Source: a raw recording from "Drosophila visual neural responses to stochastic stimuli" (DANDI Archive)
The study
The authors alter ion channel expression in single cell types of the fly motion-detection circuit and ask how the timing of these inputs affects the speed tuning of the direction-selective T4 (light-edge) and T5 (dark-edge) neurons.

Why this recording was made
It is one of many, and by its label a genetic control: CT1 driver, no manipulation. A living female Drosophila is shown visual stimuli during two-photon imaging (930 nm) of the optic lobe. T4 and T5 express GCaMP6f, brighter when calcium rises. Left: fluorescence, fixed contrast. Right: change from baseline (dF/F against each pixel's 25th percentile in this clip), black -34.2%, white +369.5%. The clip covers 0 to 59.69 s in 195 frames, about 0.31 s apart, each averaging 4 raw frames, so faster events are blurred; it is only the first 780 of 12762 raw frames. Times assume 13 Hz; the series header says 3 Hz. The session included sine-wave gratings, but what was shown when is not stored. Stripes or uniform flicker are probably stray stimulus light; black margins and jumps can come from motion correction. Scale unknown; orientation may be rotated or mirrored. The clip was not chosen for its content.

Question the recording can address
Does calcium in T4 and T5 change during the session, and if so where and when?

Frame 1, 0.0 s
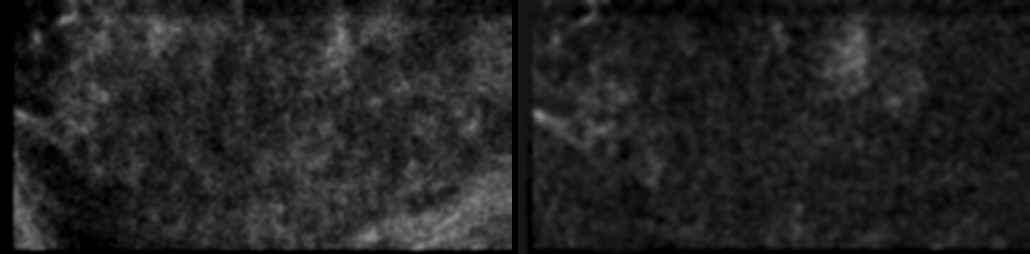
T4 and T5 are the fly's first strongly direction-selective neurons. T4 dendrites in the medulla collect light-edge signals and T5 dendrites in the lobula collect dark-edge signals. Their axons enter the lobula plate, where other work shows four layers, each preferring one cardinal direction. Each cell compares inputs from neighbouring points in visual space that arrive with different delays, so the timing of those inputs should help set its preferred speed. CT1, a large GABAergic neuron, inhibits both types through locally independent terminals. Here its driver is present without a channel manipulation, so this fly should show the unaltered circuit.

At the start, most of the GCaMP6f-labelled neuropil sits near baseline calcium, with activity confined to a few places. One compact patch of processes is clearly raised in dF/F, with a fainter raised area beside it, as expected if neurites sharing a small part of the visual map are active together, though stimulus and spontaneous activity cannot be told apart. The bright band of tissue at one corner barely rises in dF/F, so its brightness is mostly resting fluorescence, probably from denser labelling. A thin strand at the opposite edge also looks raised, but tissue movement could produce that. Layers and T4 versus T5 cannot be assigned from this frame.

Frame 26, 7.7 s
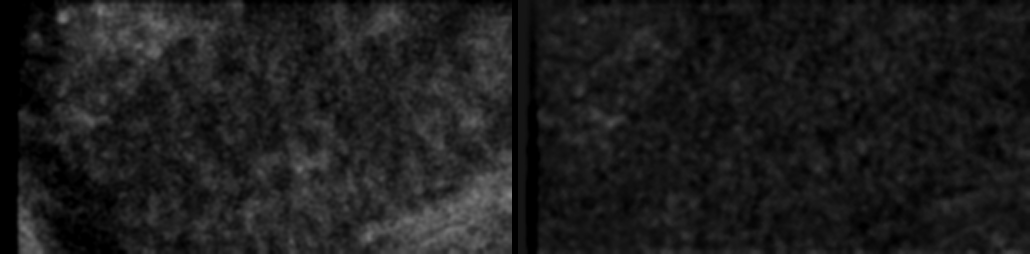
The T4/T5 processes that were active at the start have returned to baseline, and the network stays quiet for most of this interval. The compact patch and its fainter neighbour fade within the first second, are gone from dF/F by 1.2 s and do not come back. A fall this fast fits a brief calcium rise ending as calcium is pumped out and GCaMP6f lets go of it. Either the drive to those cells stopped or inhibition, perhaps including CT1's, cut it short; the movie cannot separate these.

The dense band keeps its fluorescence while its dF/F stays near baseline, supporting the view that it mainly reflects resting indicator.

From about 4.9 s, a few neurites near the edge where the strand had been flicker weakly, and at 7.7 s they form a small branched shape. This may be weak, local calcium entry, but the tissue has also shifted slightly, so movement remains possible. Nothing here resembles a response across the whole visual map.

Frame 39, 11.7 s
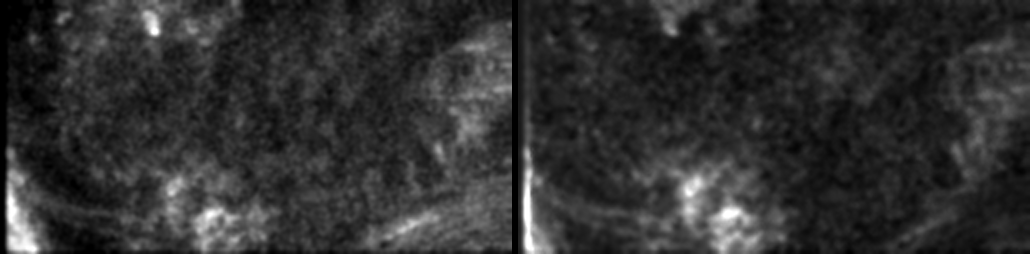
T4/T5 processes now become active in several places, and the last of them form a travelling front, ending the quiet period. The slight branched rise at 7.7 s fades by 8.9 s, so it led to nothing. By 9.8 s, neurites beside the dense band form a raised loop, and this region stays active, changing shape, through 11.7 s. At 11.1 s a short row of processes rises at the side of the neuropil farthest from the band. At 11.4 s intense spots appear just beyond it, and by 11.7 s a strong patch lies further in while the row has cleared. A smaller group across the neuropil joins at 11.4 s.

This ordered advance suggests excitation passing between neighbours in the visual map. Four other control flies show a sweep at about the same time in their recordings, so a shared moving stimulus is a far better explanation than spontaneous activity. The patch goes from baseline to bright within about 0.6 s while the dense band stays in place, so calcium entry, probably through voltage-gated channels, explains it better than movement.

The band's inner margin also rises modestly, so it is not purely resting fluorescence. At the far corner, tissue and a thin strand brighten strongly together at 11.4-11.7 s. Calcium in labelled neurites there is likely, although the outermost edge strip is partly a movement effect.

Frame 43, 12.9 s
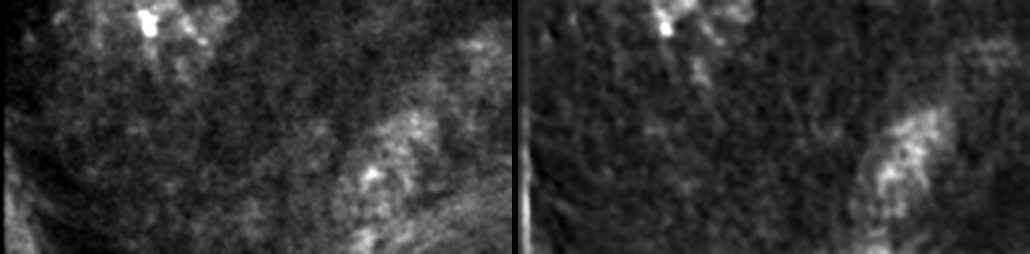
The calcium front that entered at the far side keeps travelling across the T4/T5 neuropil, along a curved strip of processes. The strong patch from the last note peaks at 12.0 s as the front passes. At each later time point the brightest group lies further toward the dense band, then alongside it, while the processes left behind return to near baseline within about 0.3-0.6 s. The dense band stays in place, so this is probably calcium entering successive neurites and quickly clearing, not tissue sliding.

T4/T5 processes are arranged as a map of visual space, so an edge or bar crossing the eye would excite neighbours in this order. The same sweep, in the same direction, appears at this time in four other control flies, which argues strongly against a spontaneous wave. A faint background light also rises at about this time, more clearly in other controls. The screen is probably brightening, so a light edge, and thus T4, is the likelier source.

Elsewhere, a small isolated cluster rises by 12.0 s and has largely faded by 12.6 s. The group across the neuropil becomes much stronger by 12.9 s, suggesting renewed drive to those cells. The loop beside the band weakens as the travelling activity approaches.

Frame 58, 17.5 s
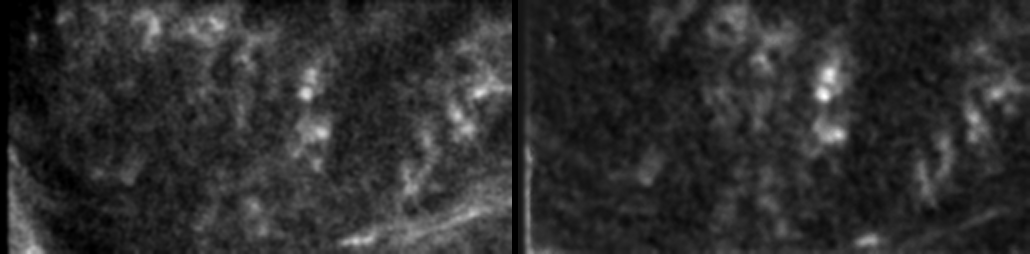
The travelling activity ends and is replaced by longer-lasting calcium in smaller sets of T4/T5 processes. The broad patch beside the dense band collapses by 13.5 s, but a row of thin neurites there stays moderately raised through 17.5 s. Unlike the quick clearing in the wake of the sweep, this suggests continuing or repeated drive. The group across the neuropil also stays active, changing shape and weakening by 17.5 s.

Between them, a small pair of processes rises weakly by 15.1-15.4 s. A line of separate spots then crosses the neuropil at 16.0-16.6 s and dims as the pair becomes the strongest signal at 17.5 s. Because the pair was active first, this is not a clean second sweep. The background light stays raised and fairly steady, with no new front, so a moving edge does not explain these groups. Another control fly shows the same sweep without comparable lasting groups, so they may depend on the fly's own activity, its state or the cells in view, although repeated visual drive is not excluded.

The dense band narrows to a sharp strand, so the focal plane probably shifted; that could reshape the row, but hardly explains the pair's selective brightening.

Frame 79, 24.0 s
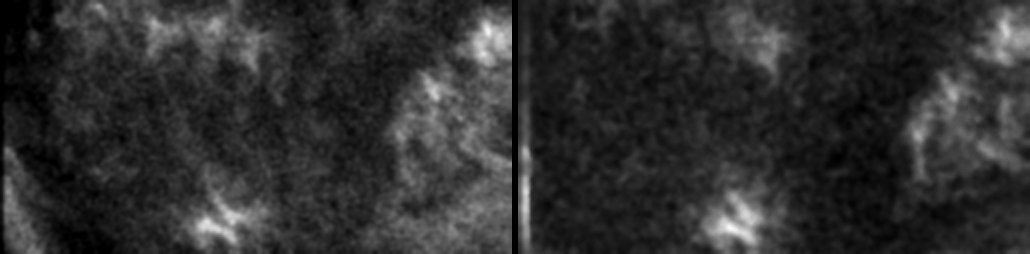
The T4/T5 network winds down, then a second travelling front enters. The pair's calcium drops by 18.5 s, partly recovers by 20.3-20.9 s and is almost gone by 21.8 s, so its drive probably fluctuated before ending. The row beside the dense band fades over 2-3 s, while the group across the neuropil flares at 18.5 s and then weakens. Activity is lowest near 21.5-21.8 s, but a compact patch beside the band is already rising, so the network is never fully silent.

That patch is strong by 22.2 s, and neurites next to it outline a loop. At 23.4 s a faint cluster appears at the side farthest from the band, at 23.7 s a stronger one lies further in, and by 24.0 s a branched patch is brighter and further in still. This is the start of a sweep from the same side as the one at 11.1 s, about 12 s later. Four other control flies also sweep at this time, so a repeated moving stimulus is very likely. The group across the neuropil is active again at 23.7-24.0 s.

The dense band broadens again, so refocusing may help reveal the loop; the advancing patches fit calcium entry better.

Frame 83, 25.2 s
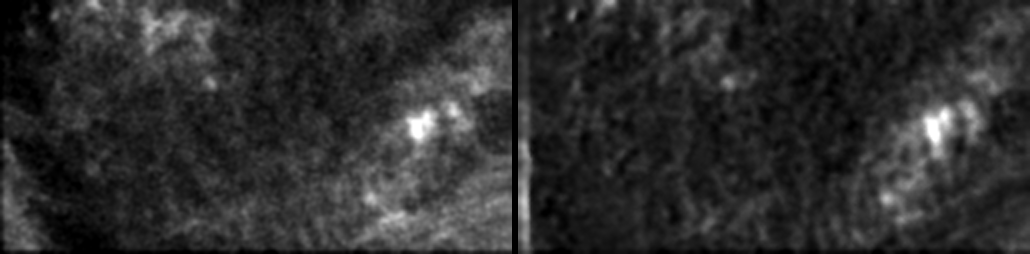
Calcium activity sweeps across the T4/T5 neuropil a second time, in the same direction and along much the same curved strip as at 11.1-13.2 s. The branched patch collapses by 24.3 s, as weaker processes rise nearer the dense band. A strong group lights up further along at 24.6 s, a broad mesh of neurites beside the band at 24.9 s, and a compact cluster still further along by 25.2 s. The loop is still visible when the strong group appears, so that group is not the loop displaced by tissue movement, although some shift may contribute to the later shapes.

Brief excitation probably passes between neighbouring points in the visual map, each clearing its calcium within about a frame or two. The matching route and duration, and sweeps at this time in four other control flies, make a moving stimulus far likelier than a recurring spontaneous wave. The faint background light is falling here, as it also does in other controls. This second front is therefore probably a dark edge, with T5 the likelier source, whereas the first came as the light rose. The far corner and its strand, which flared with the first sweep, barely rise now, as expected if they respond to brightening only.

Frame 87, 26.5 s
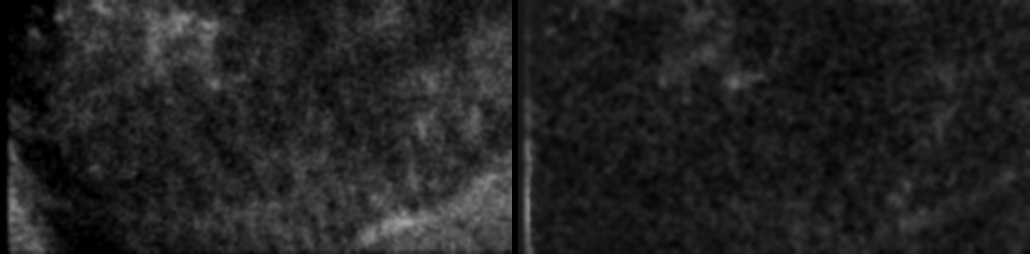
The second sweep finishes and the T4/T5 network falls almost silent. The mesh of neurites nearest the dense band loses its calcium first, by 25.5 s. The compact cluster dims into an arch, while processes beyond it, toward the edge of the imaged area, stay raised. By 25.8 s only a diffuse glow remains, and by 26.2 s it is nearly at baseline. This trailing-to-leading order fits excitation moving along the visual map and out of view, with calcium then being cleared. The dense band also changes shape from 25.8 s, so a focal shift may exaggerate the last drop.

Unlike the first sweep, this one leaves no sustained row beside the band, so that lingering activity is not a fixed aftermath. The background light has now returned to its level at the start of the clip, so the screen is probably dark, which may explain the missing drive. Across the neuropil, one small spot stays weakly raised, with a dip at 25.8 s, and a separate cluster appears only at 25.5-25.8 s. Both are too weak to show a renewed response.

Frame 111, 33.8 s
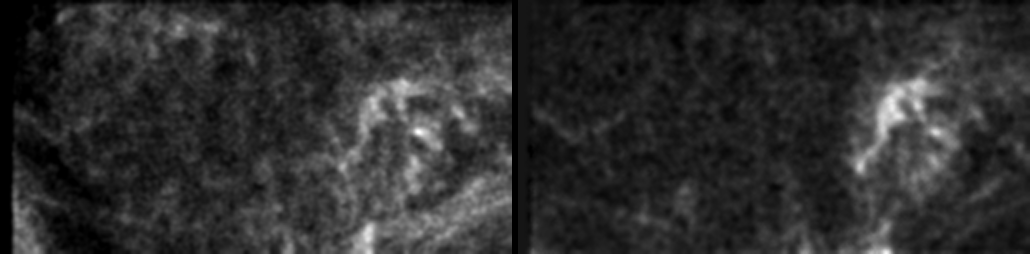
The T4/T5 network stays nearly silent for about six seconds, then a third travelling front starts beside the dense band. From 26.5 to 32.6 s, only faint, brief clusters appear and the small spot across the neuropil fades, as expected if the screen was dark and nothing moved. At 33.2 s neurites light up at the end of the neuropil where the second sweep had left the view. At 33.5 s a brighter patch lies further in, and by 33.8 s a connected arch of neurites, with a small spot at the band's edge, lies further still. The rest of the neuropil stays near baseline.

The activity therefore enters from the opposite end to the first two sweeps. An edge moving the other way across the eye would do this. Other control flies also become active at this time, and the faint background light starts to rise, so a light edge is the probable cause. The focal plane changes a little as thin lines emerge at the opposite edge, but the ordered advance over three frames is hard to explain by bright neurites moving into view.

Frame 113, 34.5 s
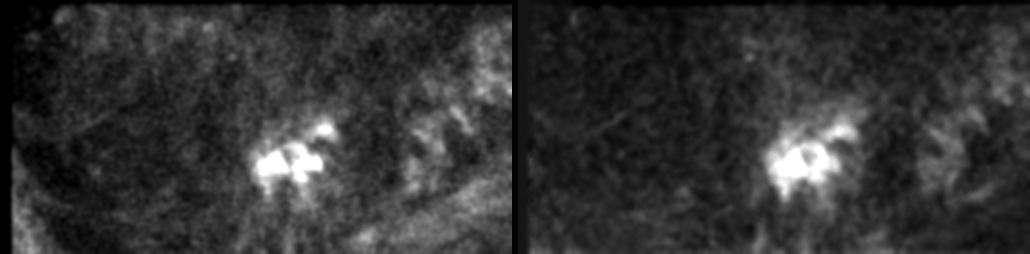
Calcium activity travels across the T4/T5 neuropil away from the dense band, opposite to the first two sweeps and along a different strip. The arch loses most of its calcium by 34.2 s as a ring of neurites at its far end lights up. By 34.5 s a larger, much brighter cluster lies further along, and the arch's former place is near baseline. The weaker processes nearer the band stay in place, so tissue sliding cannot explain this; it also confirms the arch as calcium entry.

The front runs on the inner side of the earlier route, clearly offset from it, while the tissue has drifted far less than that gap. In the lobula plate, T4/T5 axons with opposite preferred directions end in neighbouring layers (PMC7069908). The two strips are therefore probably adjacent layers of that neuropil, with a reversed stimulus silencing one set of cells and recruiting the other. Sweeps in four other control flies also reverse at this time, so a change in stimulus direction is much likelier than a spontaneous wave that happened to turn round.

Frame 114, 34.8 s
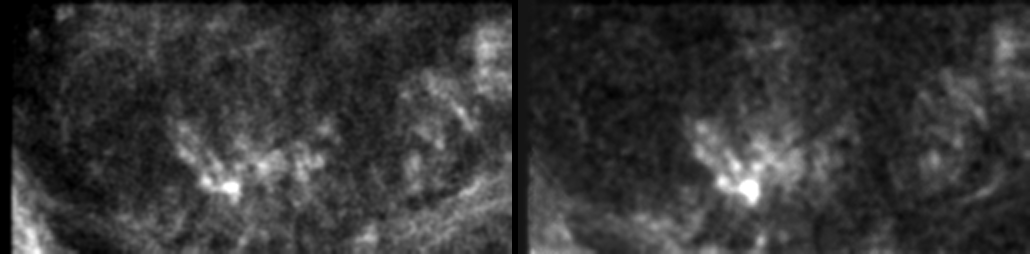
The calcium activity moves another step through the T4/T5 neuropil, still away from the dense band. The large cluster of 34.5 s loses most of its signal within one frame, leaving a patchy, moderate rise. Just beyond it, an oblique row of small spots appears, brightest at the end next to the old cluster. The spots are probably separate neurites or terminals of neighbouring cells now being excited. The weak residue suggests calcium still being cleared, or GCaMP6f still releasing it, where excitation has just passed.

A spur of the old cluster remains faintly visible in nearly the same place, so the new row is not simply the cluster displaced. Tissue at the far corner also brightens, as it did when the first sweep, but not the second, crossed that side. Both times the background light was rising, so these neurites probably respond to brightening; a focal shift is a less likely explanation. The successive positions fit a light edge moving across the visual map.

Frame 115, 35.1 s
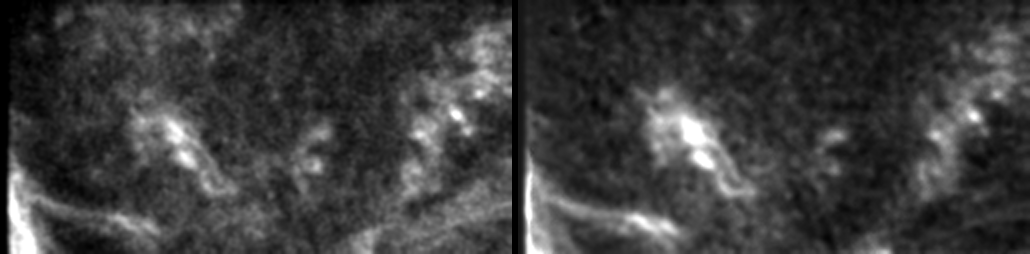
The calcium activity takes a further step away from the dense band, now shifting along the oblique row of T4/T5 neurites. The end that was brightest at 34.8 s falls to a dim loop in roughly the same place, while processes toward the other end become two intense, elongated patches with weaker activity beyond them. The old cluster's residue clears except for a small pair of spots. Because the dim loop and the pair hold position, the row is probably not just sliding, and excitation passing to further neighbours in the visual map remains the better explanation.

Beside the band, neurites that were weakly raised strengthen into a beaded row. They rise while the far group is active, with nothing travelling between them, so they are driven separately. At the opposite edge, the curved strand and the corner tissue reach their peak. Their rise as the front nears that side, seen also in the first sweep, fits calcium in labelled neurites better than a focal shift.

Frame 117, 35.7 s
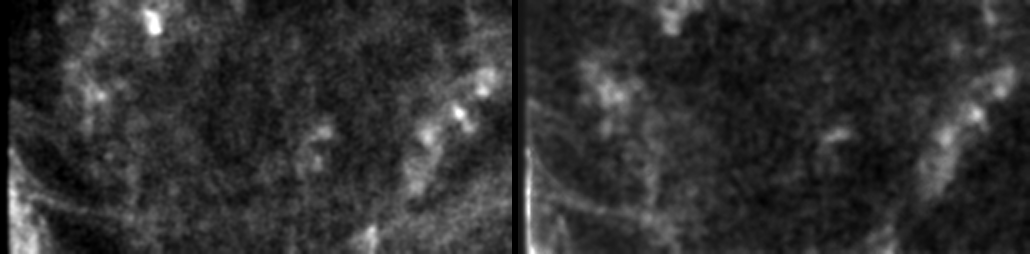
The travelling activity takes one last step away from the dense band, then fades as T4/T5 calcium clears along its route. By 35.4 s the two intense patches have broken into a weaker mesh, while a cluster further out becomes brightest. By 35.7 s the mesh is almost gone and only that outer cluster stays moderately raised. This trailing-to-leading clearance fits a moving edge leaving the imaged part of the visual map, much as the second sweep ended at the other side.

The beaded row beside the band keeps its position and much of its signal while the far group collapses. Cells there probably receive longer or repeated drive, as after the first sweep, and the row's stable spots make a focal shift a less likely explanation for it.

A compact spot at the neuropil's edge goes from near baseline to about 200% dF/F by 35.4 s, then declines. The same spot flared as the first sweep crossed this side, so it is probably an active terminal or neurite and not one that moved into view.

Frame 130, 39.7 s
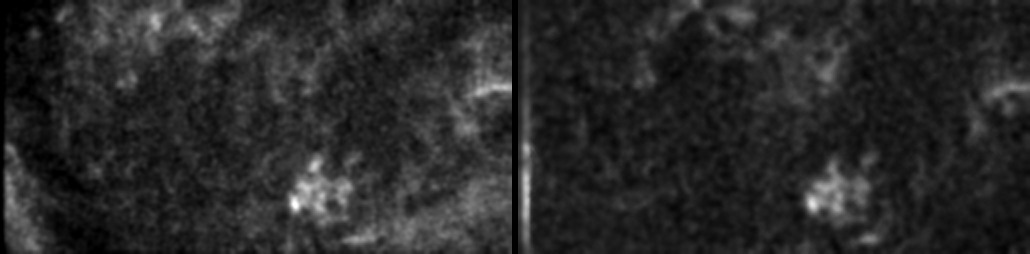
The T4/T5 activity moves from a travelling pattern to stationary groups, so the cells are being driven where they are rather than in sequence. The outer cluster clears by 36.3 s as the beaded row beside the dense band strengthens. The row peaks at about 36.9-37.5 s, then fades to near baseline by 39.1-39.7 s. Calcium there outlasts each sweep step several-fold, so excitation of these cells is probably sustained or repeated. A fine streak left at the row's end may be tissue moving into focus.

As the row declines, a group of small spots near the band appears weakly by 38.5 s and becomes intense by 39.7 s. It brightens in place, which favours calcium entry into neighbouring terminals or neurites.

The compact edge spot dims, then flares again at 37.5 s, as an active neurite would. No further front passes, while the background light stays raised as it did after the first sweep. These groups are therefore probably active under a steadily bright screen; what drives each one cannot be told.

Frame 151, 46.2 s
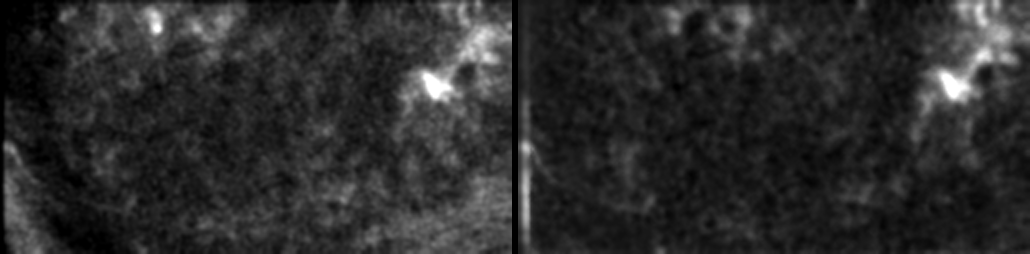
The T4/T5 network winds down in staggered groups, then one region is strongly excited. The spotted group near the dense band loses most of its calcium by 41.2-41.5 s, recovers briefly at 41.8-42.2 s and weakly again near 44.9 s, then fades, suggesting fluctuating drive. The group across the neuropil strengthens by 41.8-43.1 s and stays modestly raised, so these regions are not driven in unison. The frame shifts at 41.8 s, making shapes there less reliable.

Around the former beaded row, neurites rise weakly at 40.6-41.8 s, go quiet by 43.1 s and are only faintly raised at 44.9 s. At 45.8 s a patch appears at the end where the third sweep began, and by 46.2 s an intense branched patch lies just inside it. Because the other groups weaken or stay modest and the dense band remains, calcium entry into cells sharing part of the visual map explains this better than a focal shift.

The strong activations (about 11.7, 24.0, 34.5 and now 46.2 s) come roughly 10-12 s apart, and four other control flies are strongly activated at the same times, so they follow a shared stimulus and not a rhythm of this fly's own.

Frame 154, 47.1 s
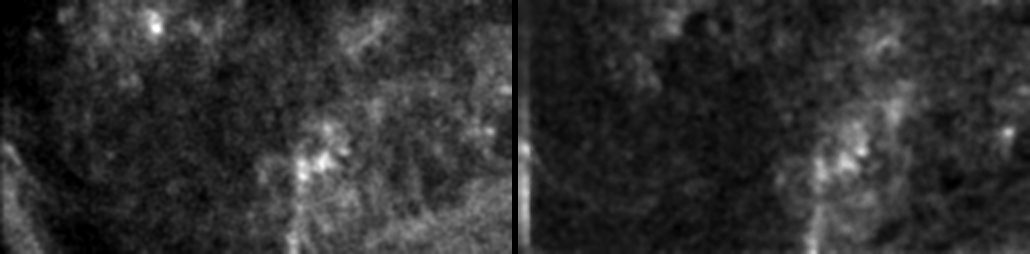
The branched patch of T4/T5 processes becomes the source of a fourth travelling sweep, so the 46.2 s activation was its start and not a stationary response. By 46.5 s the weak branch ahead of the patch is intense, while processes behind it have dimmed to a glow. By 46.8 s the peak lies further along, and by 47.1 s only a moderate cluster remains, further still, with the starting area near baseline. Neurites ahead rise faintly before the peak reaches them, and the group across the neuropil keeps its place, so tissue sliding explains this poorly. Excitation probably passes between neighbours in the visual map as each clears its calcium within a frame or two.

The route leads away from the dense band, in the third sweep's direction and along its inner strip. Returning to the strip that served this direction before supports two neighbouring layers with opposite preferences. The faint background light is now falling, as in the second sweep, so this front is probably a dark edge with T5 the likelier source. Four other control flies sweep the same way at this time. The thin strand sharpening at 47.1 s may partly be refocusing.

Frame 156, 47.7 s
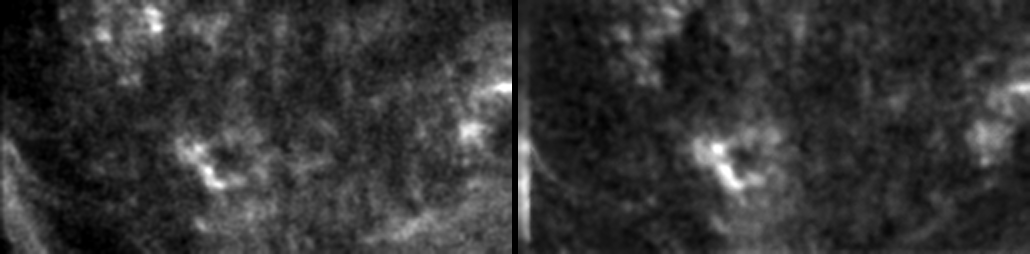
The fourth sweep has not ended: excitation keeps passing through the T4/T5 neuropil and strengthens again. The moderate cluster of 47.1 s drops to near baseline by 47.4 s as a ring of neurites further along becomes bright, and by 47.7 s an intense bent patch lies further still. A fainter strip of processes to one side advances in parallel between 47.1 and 47.4 s, so the active front is elongated, as expected if an edge or bar excites a line of neighbouring map positions. The dense band holds its place, making sliding a poor explanation. As in the third sweep, the route keeps leading away from the band.

The far corner and its strand stay low, although the front is now nearing their side. They had flared as the front crossed that side in the first and third sweeps, when the background light was rising. This again fits neurites that respond to a light edge and not a dark one.

Behind the front, processes next to the dense band rise over two frames into a strong group without activity travelling back to them. The third sweep also had delayed activity beside the band; what drives it is unclear.

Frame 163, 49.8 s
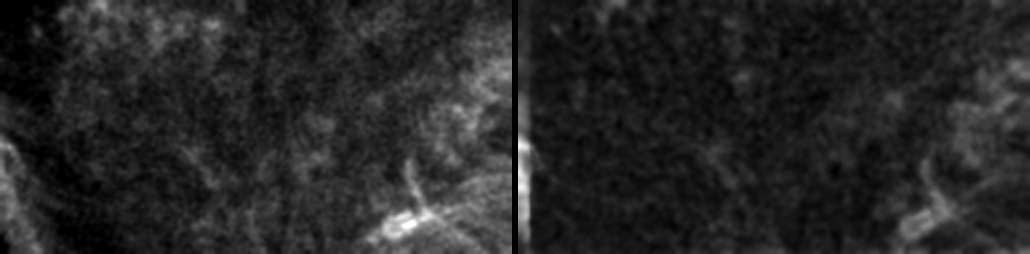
The fourth sweep finishes, and some of the T4/T5 processes it had passed are then excited again in place. By 48.0 s the intense bent patch gives way to an oblique row of neurites, brightest at the end farthest from the dense band. By 48.3 s only a small cluster beyond that end stays raised, and by 48.6 s the route is near baseline. This fits an edge leaving the imaged part of the visual map, as the third sweep seemed to end.

At 49.2 s the bent patch reappears more weakly, with nearly the same shape and position as at 47.7 s, then fades by 49.8 s. The same neurites were probably excited twice about 1.5 s apart. Their neighbours along the route do not follow in sequence, so this is a local rise and not a second front; brief reactivation or refocusing both fit.

The strong group beside the band fades by 48.3-48.6 s, and weaker activity returns there from 49.2 s. The sharp forked strand at 49.5-49.8 s probably reflects a focal shift, so its dF/F rise is weak evidence of calcium entry.

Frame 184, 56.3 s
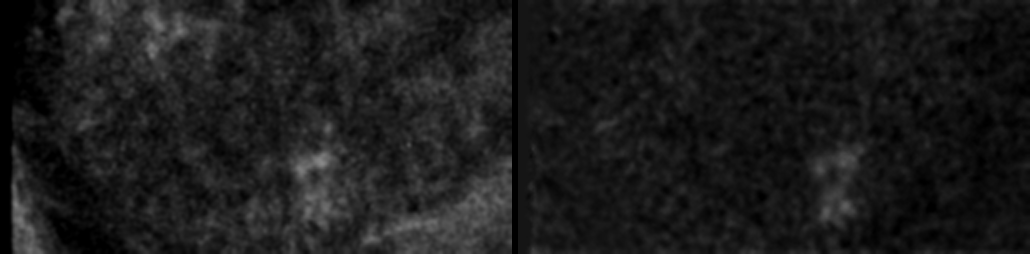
The T4/T5 network winds down to another quiet spell, then one small group of processes becomes active. The neurites beside the dense band are still raised at 51.1 s, but are near baseline by 52.0 s, ending the activity that followed the fourth sweep. From 52.9 to 54.2 s almost no calcium signal remains, much like the silence after the second sweep, as expected if visual drive was absent or ineffective.

The forked strand loses its side branch by 52.0 s and dissolves into the dense band over several seconds as the edge strip thins. This slow, joint change supports tissue drift over calcium clearance.

Neurites nearby in the neuropil rise weakly at 55.4 s and form a moderate two-lobed cluster at 56.3 s. They were already faintly visible, and the band holds its place, so local calcium entry is likely. A separate faint rise across the neuropil at 55.4 s does not last. The cluster comes about 10 s after the 46.2 s activation, so it may open a fifth cycle, but it is weaker and no travel is visible yet.

